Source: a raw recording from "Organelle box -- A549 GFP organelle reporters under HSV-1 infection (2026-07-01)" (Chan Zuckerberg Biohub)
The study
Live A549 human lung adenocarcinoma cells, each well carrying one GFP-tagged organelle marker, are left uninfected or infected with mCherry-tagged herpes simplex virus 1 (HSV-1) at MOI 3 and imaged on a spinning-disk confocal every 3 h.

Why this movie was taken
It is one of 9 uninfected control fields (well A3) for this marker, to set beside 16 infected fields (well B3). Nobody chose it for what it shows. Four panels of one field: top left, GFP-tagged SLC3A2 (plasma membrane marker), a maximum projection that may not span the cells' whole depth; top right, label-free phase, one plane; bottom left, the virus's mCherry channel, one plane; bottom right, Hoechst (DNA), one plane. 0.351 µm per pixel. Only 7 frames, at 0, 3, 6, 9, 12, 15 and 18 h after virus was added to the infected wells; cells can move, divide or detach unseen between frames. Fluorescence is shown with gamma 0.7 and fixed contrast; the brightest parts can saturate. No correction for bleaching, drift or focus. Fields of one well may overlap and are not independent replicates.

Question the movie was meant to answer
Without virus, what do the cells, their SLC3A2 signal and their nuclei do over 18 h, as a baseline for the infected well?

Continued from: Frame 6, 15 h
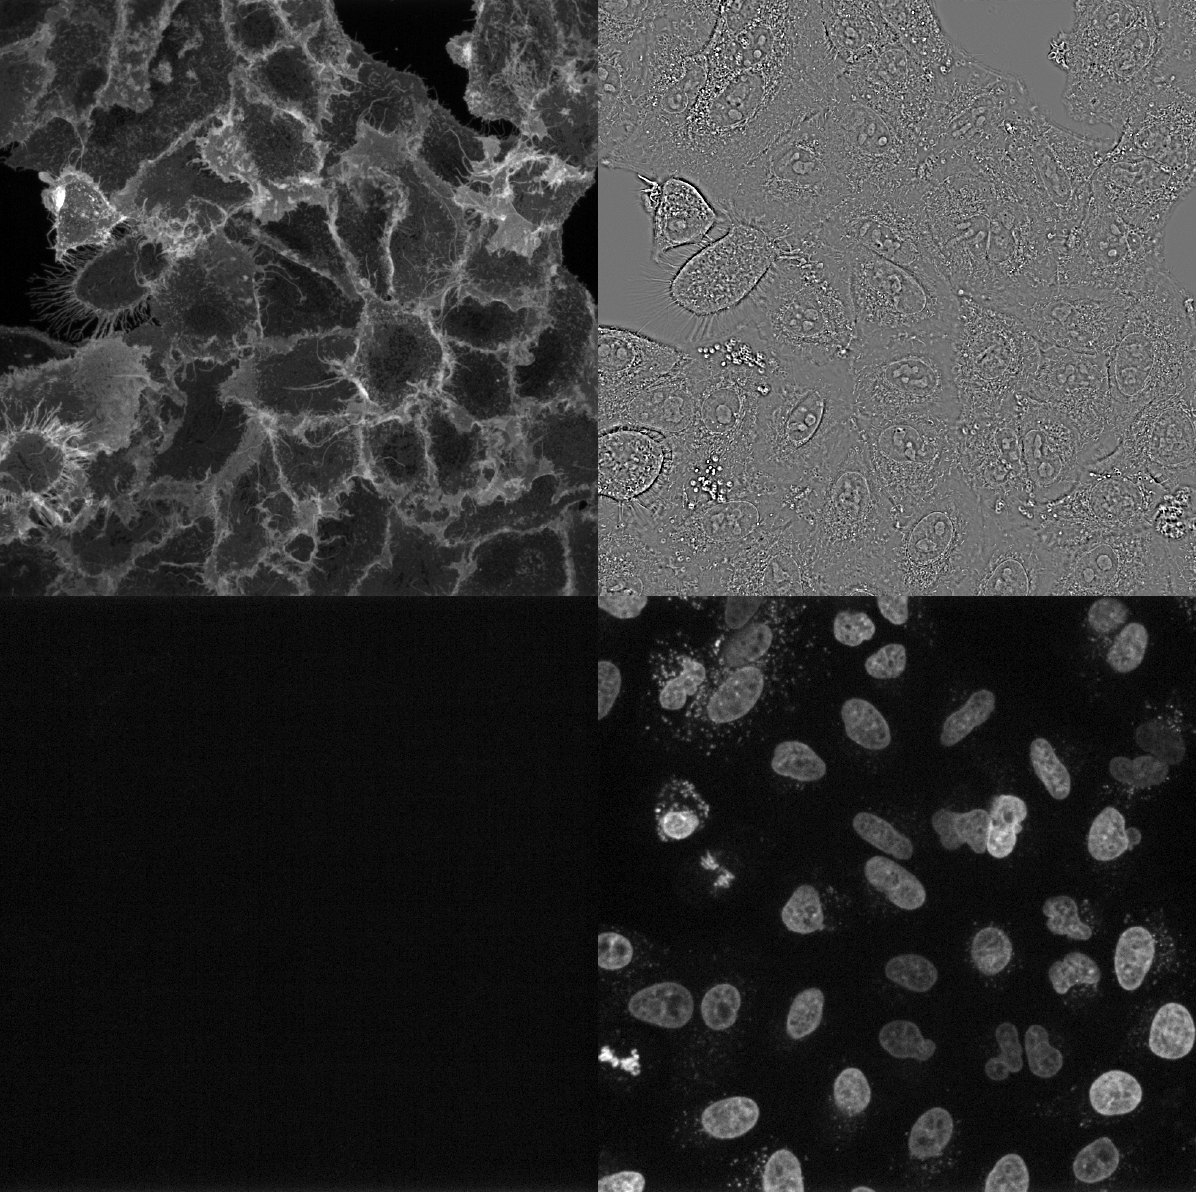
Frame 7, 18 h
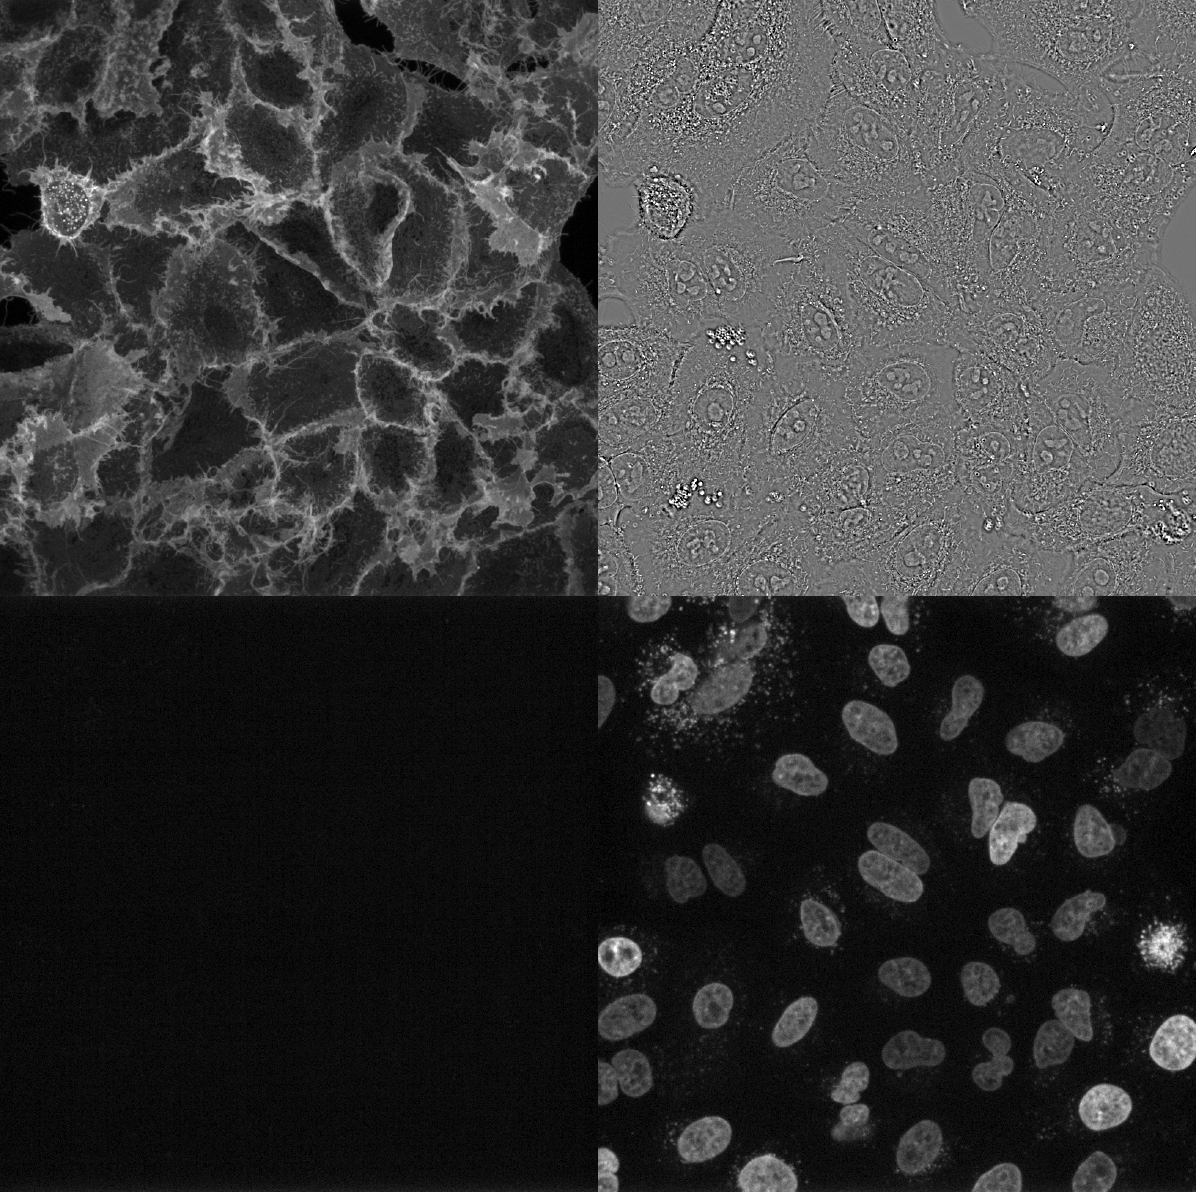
The uninfected island is still proliferating and is now nearly confluent. SLC3A2-marked cells cover about 98% of the field, against a little over 70% at 0 h, and nuclei have risen from roughly 37 to 53. Both cells in prometaphase at 15 h have finished mitosis. Each chromatin clump has given way to two dim nuclei, and the left-edge daughters have lost their radiating fibres and flattened into the free space, with an SLC3A2-marked border between them. The broad interior cell with a single round nucleus has also probably divided: SLC3A2 outlines two smaller cells there. Below it, another nucleus has become a small, crumpled pair.

At the right, a nucleus has become a radial chromatin rosette with no nuclear outline in phase, probably prometaphase, yet the cell stays flat among its neighbours. The upper gap has narrowed to slits as spreading margins meet.

The formerly isolated cell now lies against the island, oval, with SLC3A2 and Hoechst puncta and a blurred nucleus. It has survived 18 h without spreading like its neighbours. mCherry stays dark. The baseline therefore includes repeated mitoses, with rounding and retraction fibres mainly at free edges, lobed nuclei, small DNA bodies and strong SLC3A2 remodelling without virus.

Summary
Uninfected A549 cells spread, divide and progressively fill free space, held together at borders where SLC3A2, an amino-acid transporter subunit and integrin partner, is strongest. At 0 h they form a loose island of interphase cells, many with lobed nuclei. The sampled frames catch a probable metaphase plate at 3 h and a clearer one at 9 h, then probable prometaphase cells at 12 h, 15 h (two) and 18 h. Except for the last, which has no later frame, each was followed within 3 h by two small, dim nuclei. Other divisions are inferred from single nuclei replaced by pairs.

Mitotic cells at or near free edges (3, 9 and 15 h) round up, and at 9 and 15 h SLC3A2-marked fibres, probably retraction fibres, hold their footprint; crowded ones at 12 and 18 h change shape less. Daughters then flatten and rebuild borders, most clearly between 15 and 18 h at the left edge. Nuclei in the field rise from roughly 37 to 53, though migration contributes, and covered area from about 72% to 98%. Summed nuclear Hoechst falls only about 10% while its mean brightness falls about a third, as if a fixed dye load is shared among more nuclei; bleaching and focus may add to this. One rounded cell never spreads fully but survives.

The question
The movie answers this for one field. Across all seven frames, cells remain attached, crowd together and divide. SLC3A2 stays at surfaces and borders, and its local brightness changes with rounding, ruffling and overlap; its mean within cells drops about 15% here but rises in two other fields of this well, so no general trend follows. Those fields also fill in (about 62 to 93%, and 87 to 100%) and show the same Hoechst dilution. Nuclei stay mostly smooth or lobed with visible nucleoli, apart from mitotic ones. mCherry stays at background throughout. Rounding, condensed chromatin, small DNA bodies and bright SLC3A2 patches therefore need no virus. One infected field differs: cells retract (coverage about 73 to 55%), mCherry is clear by 12 h, and Hoechst shifts to nuclear rims. With 3 h gaps, division counts and lineages are uncertain. A projection cannot separate internal from surface SLC3A2, and fields of one well are not independent replicates.

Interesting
1. A small DNA body stays beside one daughter nucleus from 3 h, just after its division, to 18 h; a free one lies near another nucleus from 6 to 12 h, and a lobe at 15 h joins a three-lobed nucleus by 18 h. They could be micronuclei from missegregated chromosomes, which can last a cell cycle (PMC2851613), or nuclear blebs, which typically appear within 12 h of mitosis (PMC13761373). I am confident they exist but not which they are. Lamin and centromere staining with Hoechst z-stacks would distinguish them.

2. The rounded cell is blebbed at 0, 3, 6 and 12 h, smooth at 9 h, angular at 15 h and oval at 18 h, with SLC3A2 puncta throughout and an intact nucleus at 3 and 15 h. Its cortex is probably contractile but poorly adherent; slow dying is less likely. In stem cells, such dynamic blebbing is myosin-dependent and stops on laminin (PMC6414319). A blebbed cell in another control field also lasts 18 h. Minute-scale imaging with a caspase reporter and myosin inhibition would test this.

3. Intense SLC3A2 patches in the upper-right cell from 0 to 6 h are gone when it is in metaphase at 9 h. Internalised transporter may disperse or recycle before division, or surface folds may have unfolded. The link to mitosis rests on one cell. Z-stacks with surface-only antibody labelling and an endosome marker would test it.

